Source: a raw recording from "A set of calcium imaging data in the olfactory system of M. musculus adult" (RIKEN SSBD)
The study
In vivo two-photon GCaMP imaging of the adult mouse olfactory system, from sensory neurons to mitral/tufted cells, comparing activity during nasal airflow and during odors at several dilutions.

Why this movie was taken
It is one recording of many, not chosen for what it shows, and may be uneventful. A living, tracheotomized mouse expresses GCaMP3 (brighter when calcium rises) in mitral/tufted cells of the olfactory bulb; that these are dendrites in glomeruli is inferred. Artificial sniffing runs at one cycle per 0.6 s (inferred). The odor is ethyl hexanoate 1:100 (inferred from the file label), given for 12 s. Onset near 55 s, so an end near 67 s, is inferred; stimulus and sniff times were not recorded. Both panels show the same 449 x 24 µm strip. Top: fluorescence, lightly smoothed. Bottom: dF/F against the 48-53 s mean, blurred by 4 µm: black no change, red +30%, yellow +80%, white +150% or more, blue -25%, cyan -50%. Frames are 0.102 s apart, each the mean of 3 scans, covering 48.0-75.8 s of an 81 s recording. Motion and bleaching are uncorrected; detector offset is not subtracted.

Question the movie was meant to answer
Does calcium in the strip change around the odor period, and if so where, when and in what direction?

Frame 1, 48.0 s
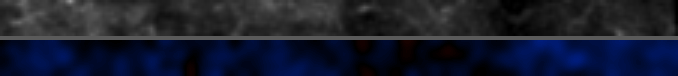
The mitral and tufted cells filmed here are the output neurons of the olfactory bulb. Each typically sends one apical dendrite into a single glomerulus, where its tuft receives glutamate from the axons of sensory neurons sharing one odorant receptor, while periglomerular and short-axon cells shape that input through inhibition. Firing and synaptic drive let calcium into the dendrites and GCaMP3 brightens, lagging the spikes by a few hundred milliseconds; falling calcium dims it. The fine, tangled processes in the strip fit glomerular tufts, and the darker gaps may be borders between glomeruli or vessels. Because the trachea is bypassed, air moves through the nose only when the artificial sniff draws it, and airflow alone can drive sensory neurons mechanically. Ethyl hexanoate, expected near 55 s, will test which tufts are excited, which are suppressed, and how that rides on the sniff rhythm.

Before odor, the tufts are at rest: calcium sits slightly below its 48–53 s mean along most of the strip, most clearly in a broad stretch near one end, with only a few small spots marginally above it. This could be the low phase of a sniff-locked or spontaneous fluctuation, but noise or slight tissue movement could also produce it, and one frame cannot decide.

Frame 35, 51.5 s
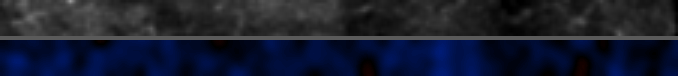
The tufts are at their pre-odor baseline, but they are not still: calcium rises and falls together along the whole strip about every 0.6 s, matching the artificial sniff. Each cycle swings by only about 8–12% from low to high, largest in the far-end tufts, and about six cycles pass by 51.5 s. The high and low moments therefore belong to one rhythm, and the dip near one end at 48.0 s was its low phase, as is the dip at 51.5 s.

Such a rhythm without odor fits airflow-driven input: moving air is thought to activate sensory neurons partly by mechanosensation (PMC7378796), and they would pass this on to the tufts. The regions rise nearly in step, within about 30 ms, so neighboring glomeruli share the drive. The dark gaps brighten too, so out-of-focus light or a small pulsation of the tissue may contribute, although the tissue hardly moves sideways at this rhythm. An odor response must be larger than this sniff-locked wave, or differ in timing between glomeruli.

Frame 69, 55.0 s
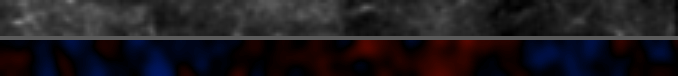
The mitral/tufted tufts keep following the sniff at their baseline, and no odor response has begun by 55.0 s. Calcium still rises and falls about every 0.6 s by roughly 8–12%, around a mean that stays within a few percent of the 48–53 s level. The weak rise in the dimmer tufts beyond the central dark border near 52.5 s is one sniff peak, gone half a cycle later.

At 54.3 and 55.0 s the central tufts are weakly raised while the outer parts are mixed or low. The central values, about +1 to +5%, do not exceed earlier sniff peaks, so they need no odor and no slow build-up. Airflow-driven input from sensory neurons remains the likely source. The outer parts have returned to about the lower half of their own cycle. Odor-driven excitation would have to break out of this range.

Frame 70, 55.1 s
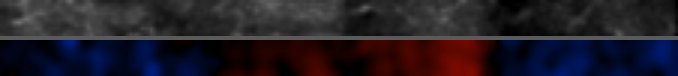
The tufts between the central dark border and the next dark gap are now gaining calcium together and beginning to leave the sniff-locked range. Averaged along this stretch, calcium reaches about +10%, above the roughly +7% of its highest earlier sniff peaks, and it is strongest beside the far gap, where it stops abruptly. The stretch is about 85–95 µm long, about the size of a mouse glomerulus, so the tufts inside probably share input from one receptor type. The brighter tufts on the other side of the central border are only weakly raised, near +3%.

The rise is still under +30%, and one frame cannot separate early ethyl hexanoate drive from an unusually strong airflow-driven sniff. A slight tissue shift could also alter dF/F at a dark border, though it would less easily lift the whole stretch.

Both outer regions are slightly below baseline, at about −3 to −7%. That is no deeper than the low phase of their earlier sniff cycles, so it is not evidence of inhibition.

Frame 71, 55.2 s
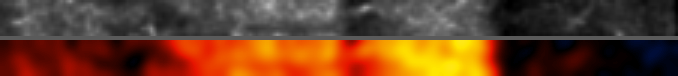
The mitral/tufted tufts in the middle of the strip are now strongly excited: within 0.1 s calcium jumps from under +30% to nearly +80% beside the far gap, and to roughly +50–60% in the brighter tufts across the central border. This far exceeds the 8–12% sniff-locked wave seen before. The onset time was itself inferred from such signals, so agreement with it proves little, but three repeat trials of this strip rise within about 0.2 s of the same moment. Timed delivery of ethyl hexanoate with a sniff is therefore more likely than a chance airflow burst. Such a steep rise in a slow sensor like GCaMP3 suggests many sensory axons released glutamate nearly together.

The stretch beside the gap led and remains strongest. Two stretches separated by a weaker border probably mean at least two responsive glomeruli. The tufts beyond the gap barely move, so a whole-field brightness change is unlikely, and structures hold their place, arguing against a large sideways shift.

The outer region next to the brighter tufts turns weakly positive, so its dip at 55.1 s was not sustained suppression; scattered light could contribute to this rise.

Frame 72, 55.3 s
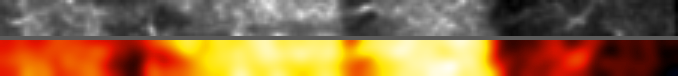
Excitation is still climbing and is spreading to tufts that lagged by about 0.1 s. Beside the far gap, calcium rises from about +80% to well above +100%. The brighter tufts across the central border pass +80% and nearly catch up, so the two central stretches probably receive strong, almost synchronous sensory input.

The tufts beyond the far gap, almost flat at 55.2 s, now reach roughly +30–40% in a patch, while the strip's end stays near baseline. The opposite outer region climbs to about +40%, and a weak zone separates it from the strong tufts. That dip argues against scattered light as its only source and suggests another glomerulus, though out-of-focus light may contribute. Later, weaker responses could reflect receptors less sensitive to ethyl hexanoate; detector offset also understates dF/F in dim tufts.

No suppression is visible. Whether calcium falls and rebuilds with each sniff will help separate sustained odor drive from a single burst.

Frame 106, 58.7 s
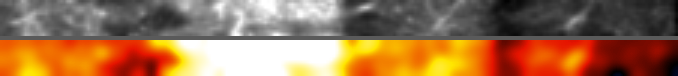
The tufts hold a strong response over several sniffs, and each sniff now pumps calcium up and down, so ethyl hexanoate is driving them breath by breath. In the outer region next to the brighter tufts, calcium swings between about +55% and +85% every 0.6 s, several times its pre-odor swing; the patch beyond the gap and its oblique process follow the same beat. The brighter tufts reach the peak of each cycle about 130 ms earlier than these outer regions. Before odor all were in step, so the odor has given glomeruli different sniff phases, probably because strongly driven receptors fire earlier in the cycle.

The two central stretches also part ways. Both pass +150% by about 55.6 s and probably reach +190–200%, judging from raw fluorescence. The brighter tufts then ease to about +150%, a decline partly hidden by the scale, whereas the stretch beside the far gap, which led, fades from about 57.0 s to +60% by 58.7 s. Because its neighbor stays high, a general loss of odor is unlikely. Adapting sensory neurons or stronger inhibition could each cause the fade; calcium alone cannot separate them. The outer region eases slightly after 56.5 s, the patch beyond the gap holds near +40%, and no region is clearly suppressed.

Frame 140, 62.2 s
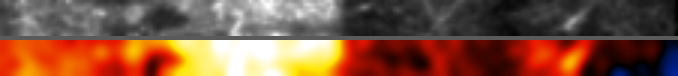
The stretch beside the far gap, first to respond, has nearly shut off while odor is presumably still present. Averaged over sniffs, its calcium falls from about +60% to +15%, halving roughly every 1.5 s, so the decline probably tracks fading drive as well as GCaMP3 decay. Work on other glomeruli supports both adaptation of peripheral input (PMC4585128) and adaptation within the bulb (PMC8474650). The brighter tufts ease only from about +145% to +125–130%, and the patch beyond the gap holds near +35–40%, its oblique process peaking near +60% with each sniff. Such divergence makes odor loss or bleaching a poor explanation.

Sniff-locked waves persist in all these tufts, and the brighter tufts now lead the outer regions by about 175 ms. The far-end tufts ride the same wave around +10–15%; only the extreme edge dips below baseline in the low phases, so suppression is not shown there.

A compact structure, about 10 µm across, lights up late beside the dark void near the opposite outer region: it starts near 59.5 s, peaks at about +75% at 61.3 s, then eases. It shows almost no sniff rhythm. A cell body, perhaps of a tufted cell, with slow activity of its own would fit; repeat trials show the same late start.

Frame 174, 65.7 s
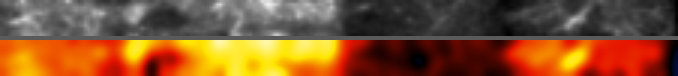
The tufts at the far end strengthen late in the odor: their mean calcium climbs from about +10% to +30% between 62.5 and 64.5 s, while the sniff-locked swing grows from about 15% to 25% and its peaks reach about +45%. The rise builds over three or four sniffs rather than in one step. The neighboring patch and its oblique process grow with them on the same beat. Each sniff is therefore driving these tufts harder, whether by facilitating sensory input or by relaxed inhibition. In other glomeruli, successive odor inhalations can facilitate or adapt glutamate input (PMC8059884). Repeat trials do not show this late growth, so it is not a fixed property of the glomerulus, and a small focus drift cannot be excluded even though the tissue stays put sideways.

The brighter tufts decline from about +125% to +100%, yet their swing per sniff grows to about 33%, with deeper lows between sniffs. They still lead the outer regions by roughly 180 ms. The stretch beside the far gap is down to about +10%.

The compact structure dims to +30% at 64.0 s and relights to about +65%, a slow wave of several seconds with little sniff rhythm, unlike its neighbors.

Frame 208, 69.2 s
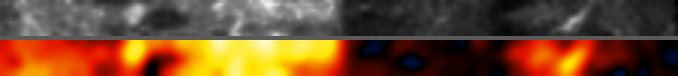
The odor drive appears to end here, about 12 s after it began, and glomeruli answer in opposite directions. Around 67.0 s the sniff-locked swing collapses: from about 24% to 6% in the outer region next to the brighter tufts, and from 25% to 5% at the far end. Mean calcium there falls from about +50% to +33% and from +30% to zero. The brighter tufts instead rebound, from about +98% to +123% by 67.7 s, then sink to +97% by 69.2 s, with their own swing cut from about 33% to 8%. Even the nearly silent first stretch rises briefly, from +7% to +16%, before settling near +4%.

Three repeat trials show the same rebound of about 20% and a weaker sniff rhythm at the same time, so this is an off-response rather than a focus shift. Release from inhibition, or recovery of tufts or sensory axons that had been driven too hard to keep firing, could cause it; calcium alone cannot choose. Off-responses are also known in juxtaglomerular neurons (PMC3578271). The complete fall of the far-end tufts is particular to this trial, so some focus change there remains possible.

The compact structure dims from +76% at 66.7 s to +45% at 68.3 s and relights, on its own slow schedule.

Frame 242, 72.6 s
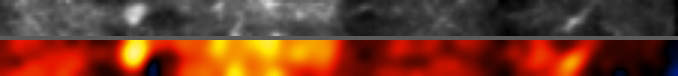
The mitral/tufted tufts are winding down slowly after the odor. The brighter tufts fall from about +97% to +60%, averaged over sniffs, with hot spots outlasting the tissue between them. The opposite outer region eases from about +39% to +30%, while the patch beyond the gap and its oblique process hold near +30% and +42%. This tail, over 5 s long, outlasts expected GCaMP3 decay, so lingering odor or continued firing is probable.

The sniff rhythm is back, about 10–14% per cycle, close to its pre-odor size. The glomeruli are no longer in step as they were before odor, however: the outer regions now peak a quarter to more than half a cycle after the central ones. Airflow-driven input therefore seems to meet a bulb still altered by the odor.

The first-responding stretch, near +4% at 69–70 s, recovers to about +15%, its sniff peaks growing. Recovering sensory neurons or waning inhibition would explain this. The far-end tufts also climb back, from about +3% to +10%.

The compact structure brightens to about +85% near 71.9 s, above +100% at its center, and barely eases. It fades and grows independently of its neighbors and lacks their sniff rhythm, supporting a separate cell with slow activity.

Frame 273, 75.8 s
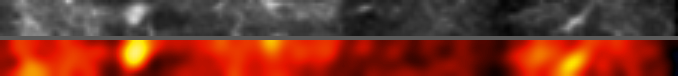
Sniffing still drives the tufts, and the first-responding stretch has come back more strongly sniff-locked than it was before odor. Its calcium rises from about +15% to +34% at 74.5 s and stays near +30%, swinging by about 24% with each sniff, twice its pre-odor swing; the low value at 75.8 s is one low phase. Three repeat trials show the same late return. With odor presumed gone, recovering sensory input that responds to airflow or residual odor, or lifted inhibition, is the likely cause.

The brighter tufts finish most of their decline, from about +60% to +45% by 73.5 s, then level off. The far-end tufts continue to recover, from about +10% to +20%, and the opposite outer region stays near +30%. Their brief brightening around 74 s is largely one sniff peak, so no separate event or focus shift is needed. The outer regions still peak late, by roughly half a cycle, relative to the central tufts.

The compact structure dims to +44% at 74.1 s and recovers to about +70%, with its center near +100%, continuing its slow waves. The firmest results are odor-timed excitation of the central tufts, one fading early and the other persisting, with sniff-locked drive throughout; no suppression is established.

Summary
Mitral and tufted cells receive odor input from sensory axons in glomeruli, shaped by local inhibition; GCaMP3 reports the resulting dendritic calcium with a lag. From 48 to about 55 s, the tufts followed the artificial sniff in step, by 8–12% every 0.6 s, which fits airflow-driven input. From 55.1 s, the central tufts were strongly excited: the stretch beside the far gap led by up to 0.1 s, the brighter tufts followed, and both passed +150% by about 55.6 s. The outer regions responded about 0.1 s later and more weakly. Each sniff then drove larger waves, and the brighter tufts peaked 130–180 ms ahead of the outer regions. The first stretch faded from 57 s to about +10% by 65.7 s, through adaptation, inhibition or both. The brighter tufts eased to about +100%. Near 67 s, sniff-locked swings shrank and the outer regions fell, while the brighter tufts rebounded by about 25%; this off-response recurs in three repeat trials. By 75 s the brighter tufts had eased to about +45%, and the first stretch had regained a strong sniff rhythm near +30%. The central borders fade over about 10–20 µm, so they are more likely glomerular edges than joins in the scan.

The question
Answered for timing and direction; less so for cause. Calcium rises around the odor period, most strongly in the two central stretches, starting at 55.1–55.3 s and far exceeding the sniff-locked baseline (compare 48.0 and 58.7 s). The direction is upward; dips are sniff troughs or stay within a few percent of baseline, so suppression is not established. Divergence is clear between 58.7 and 65.7 s: one stretch nearly returns to baseline while the other persists. Sniff modulation is resolved, growing in most regions during odor and shifting in phase between glomeruli. An end near 67 s is supported by the shared drop in sniff-locked swing and the rebound. Ethyl hexanoate is the likely cause, since repeats begin within about 0.2 s of each other, but its identity and delivery times are inferred and none of the available trials is a blank-air control. Late growth of the far-end tufts at 62–67 s is absent from the repeats and less certain; focus change there is not excluded.

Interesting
1. Two strongly excited stretches share an onset but not a duration, and the early fader recovers a sniff rhythm after odor that is about twice its pre-odor size. They could be glomeruli whose receptors adapt differently, or whose tufts receive different inhibition. I am confident of the divergence, which repeats, not its cause. Imaging sensory axon terminals alongside tufts across concentrations, and blocking GABA receptors, would separate these.

2. A compact structure about 10 µm across brightens from 59.5 s and then waxes and wanes over about 5 s, peaking near 61.3, 66.7 and 71.9 s, with almost no sniff rhythm. It could be the cell body of a tufted cell with slow, odor-triggered activity. The late start repeats across trials but later peaks do not keep fixed times, so I am fairly sure it is independent activity and unsure of its identity. Volumetric imaging with a red cell marker, then patch recording, would test it.

3. Odor moves glomeruli out of step with one another, and the brighter tufts rebound when odor ends. Sniff phase could carry odor information beyond response size. I am confident of both events, less of their mechanism. Recording nasal airflow and odor by photoionization with sensory-terminal imaging would show whether input timing or bulb inhibition sets the phase and the rebound.

